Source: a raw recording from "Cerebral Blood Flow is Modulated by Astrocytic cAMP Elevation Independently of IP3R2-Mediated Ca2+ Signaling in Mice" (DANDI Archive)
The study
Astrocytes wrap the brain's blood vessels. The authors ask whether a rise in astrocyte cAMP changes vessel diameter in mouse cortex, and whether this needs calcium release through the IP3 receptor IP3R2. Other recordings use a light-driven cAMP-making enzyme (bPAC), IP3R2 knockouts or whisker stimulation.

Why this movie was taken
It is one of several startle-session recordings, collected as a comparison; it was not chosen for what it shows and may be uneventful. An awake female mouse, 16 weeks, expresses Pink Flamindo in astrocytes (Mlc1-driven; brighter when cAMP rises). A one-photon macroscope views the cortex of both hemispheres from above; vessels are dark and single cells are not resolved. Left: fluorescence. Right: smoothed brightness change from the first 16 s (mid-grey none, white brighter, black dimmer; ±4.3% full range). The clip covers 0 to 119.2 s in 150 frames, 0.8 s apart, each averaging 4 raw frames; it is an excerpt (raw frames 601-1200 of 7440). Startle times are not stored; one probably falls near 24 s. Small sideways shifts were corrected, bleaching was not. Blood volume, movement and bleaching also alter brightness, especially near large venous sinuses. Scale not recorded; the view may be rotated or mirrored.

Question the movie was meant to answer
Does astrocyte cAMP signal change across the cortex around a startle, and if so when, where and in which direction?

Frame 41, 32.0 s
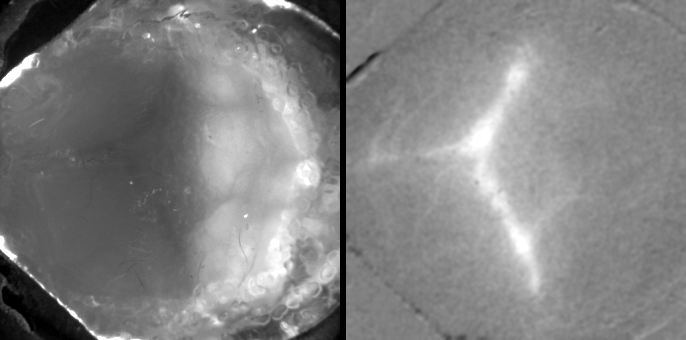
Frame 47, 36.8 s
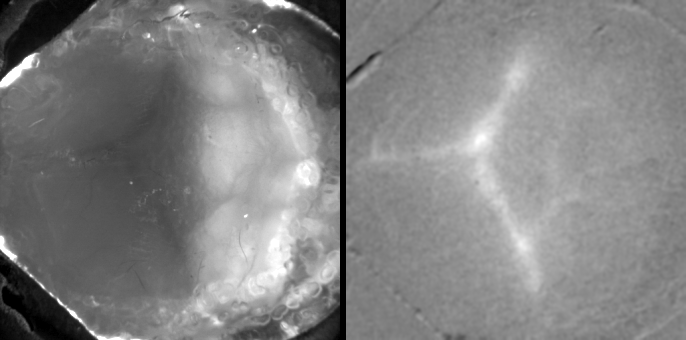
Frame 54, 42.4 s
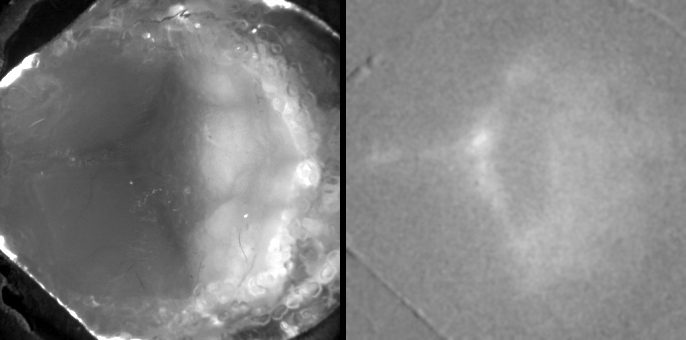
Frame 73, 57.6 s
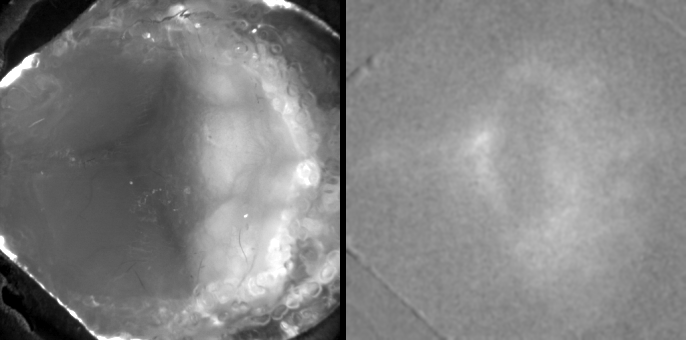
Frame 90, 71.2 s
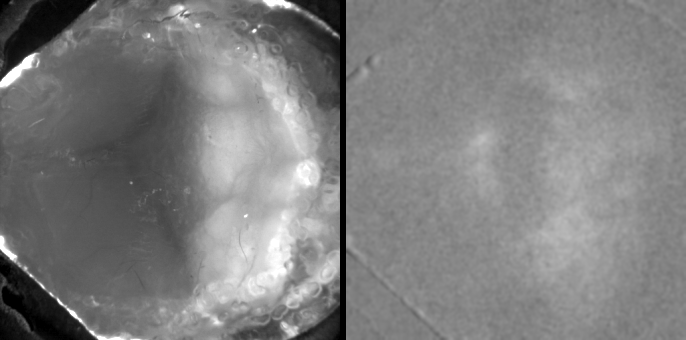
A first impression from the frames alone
Slow, diffuse tissue brightening grows while the sinuses dim, and lasts tens of seconds. Seen: from about 30 s the lobes brighten to about 1.4% by 40.8 s, cortex to about 0.4%. Both hold until about 65 s and halve by about 91 s. The surface outside the brain does not follow, and the rise continues while the venous signal falls. Known: beta-receptor-driven cAMP in astrocytes can build over tens of seconds. Inference: this is the best candidate for a Pink Flamindo response to arousal. If the lobes are cerebellum, Bergmann glia could be the responding cells. Lower capillary blood volume explains it about as well, because faster fluctuations are shared by lobes, cortex and sinuses.

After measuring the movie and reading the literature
Slow glow behind cortex after a startle
In five of five mice, tissue behind the cortex (probably the cerebellum) slowly brightens for about a minute after a probable startle while the cortex changes three to five times less; a slow rise of the messenger cAMP in glial cells is a leading explanation, but no control here separates it from a local fall in blood content.

The decisive controls are missing: no cAMP-blind fluorophore, no haemoglobin signal, no beta-blocker, and one event per mouse. What follows shows a real slow signal; its cause is inferred.

An awake mouse with a cAMP sensor in its astrocytes was probably startled near 23-24 s. The field flashed brighter, the venous sinuses most, as expected when vessels lose blood. Behind the sinus fork a second, slower change followed. The lower lobe fell to +0.11% by 26-28 s, climbed to +1.44% at 40-44 s and +1.55% at 60-71 s, and fell to +0.44% by 104-119 s, while the sinus declined steadily. The area outside the brain stayed flat.

The slow caudal rise occurs in 5 of 5 startled mice, +0.40 to +1.45% at 45-80 s, against +0.08 to +0.42% in cortex. It survives removal of the sinus or cortical trace by every variant tried. Four-frame averaging or 8-bit display cannot create a minute-long, region-bounded reversal; the excerpt only limits the number of events. From the Y of the sinuses I infer that the lobes are mainly cerebellum. The cortical share of the claim fails: most of it moves with the sinus. Dim, offset-laden cortex could still hide a response.

Is it cAMP? For: the slow phase has another spatial pattern than the fast vascular phase, with relatively less cortex, in 5 of 5 mice, and in one mouse the lobes stay bright after the sinus drops below baseline. Mixed: if blood were leaving, vessels should brighten more than tissue. They brighten less in 2 of 5, equally in 2, and more in 1, and part of the difference outlasts the rise. Against: a second sinus event in one mouse was followed by no new slow rise, though it may not have been a startle, or the response may have been refractory. Brightness dips in two mice show that local blood alone can change the signal this much. Fluorophores that sense nothing change about 1% with behaviour. I give cAMP about 48% and local blood about 38%; pH and swelling are untested.

In print, the same sensor showed no detectable startle response in auditory cortex, but slow beta-receptor-dependent rises after prolonged noradrenergic drive. Bergmann glia show noradrenaline-driven calcium during arousal. A startle-evoked cAMP signal in cerebellar glia would be new, but I could not open the source paper, and it may show one. Averaging all startles, with a dead sensor and propranolol, would settle it.

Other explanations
A. Local fall of capillary or venous blood content in the lobes, independent of the sinus: about 38%. For: in 209 vessels brighten more than tissue throughout the slow phase; local brightness dips of -0.6% (209) and -2.7% (208) at 26-36 s show that local blood can depart from the sinus by this much; fast fluctuations are shared (r=0.71-0.96); GFP, which senses nothing, changes by about 1% at locomotion onset, heterogeneously, also in widefield (PMC12119086). Against: spatial ratio (5 of 5), excess of tissue over vessels in main; the rise does not scale with the dip (210 and main show no clear uncorrected dip).
B. pH, redox, cell swelling or autofluorescence: about 10%; untested.
C. Drift, focus, movement, bleaching: about 4%. The main-movie rise reverses, is region-bounded, is absent outside the brain.
D. Baseline difference exaggerates the lobe/cortex contrast (can coexist). After subtracting the display floor as a bound, lobe v cortex residuals are 1.14 v 0.13, 1.92 v 0.33, 1.59 v 0.32, 0.90 v 0.16, 1.38 v 0.17%. The gap stays, but skull, autofluorescence or low expression may hide a cortical rise.

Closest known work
Nearest: PMC6981284 (opened): same sensor, awake mice; 10 s air puff raised astrocyte Ca2+ but gave no detectable cAMP change in auditory cortex (104.0 ± 1.7% of baseline); fear conditioning and prolonged noradrenergic axon stimulation gave slow cAMP rises, the latter blocked by propranolol. Same: slow time scale, little cortical response to startle. Differs: two-photon, cortex only. Left as new: a slow startle-evoked signal behind the cortex, if it is cAMP.
PMC4488625 (opened; review) and PMC7710743 (opened): noradrenaline/alpha1-dependent Ca2+ in Bergmann glia during arousal or locomotion. Same probable cells and trigger; Ca2+, not cAMP.
PMC5544736 (opened): the sensor, tested in cortical astrocytes in vivo.
PMC12119086 (opened): haemodynamic occlusion with GFP, the main rival.
PMC10487464 (opened): startle-related activity offered as cause of a vascular response; no cAMP.
PMC13355343 (abstract only): noradrenaline raises cAMP in olfactory-bulb astrocytes.

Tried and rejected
Right-panel saturation, smoothing or display scaling: rejected for the lobes, as the inverted left panel gives the same traces. Four-frame averaging cannot create a rise of tens of seconds. Excerpting fixes the baseline to 16 s and gives one event per mouse; it cannot create the shape but prevents trial averaging. Display gamma and 8-bit steps average out over large regions. Sinus bleed-through: rejected for the lobes, kept for most of the cortical and midbrain-band rise (midbrain band 92% shared in main). My first reading that vessel contrast favours tissue in 4 of 5 mice was withdrawn after the bootstrap (2 of 5). My first argument from the early dip was narrowed: an uncorrected dip clearly below baseline exists in only 2 of 5 mice (209, 208), with cortex/lobe ratios of 0.8 and 0.6. Timing in 208 after 84 s is contaminated by a second event; 210 peaks earlier (about 37-40 s).

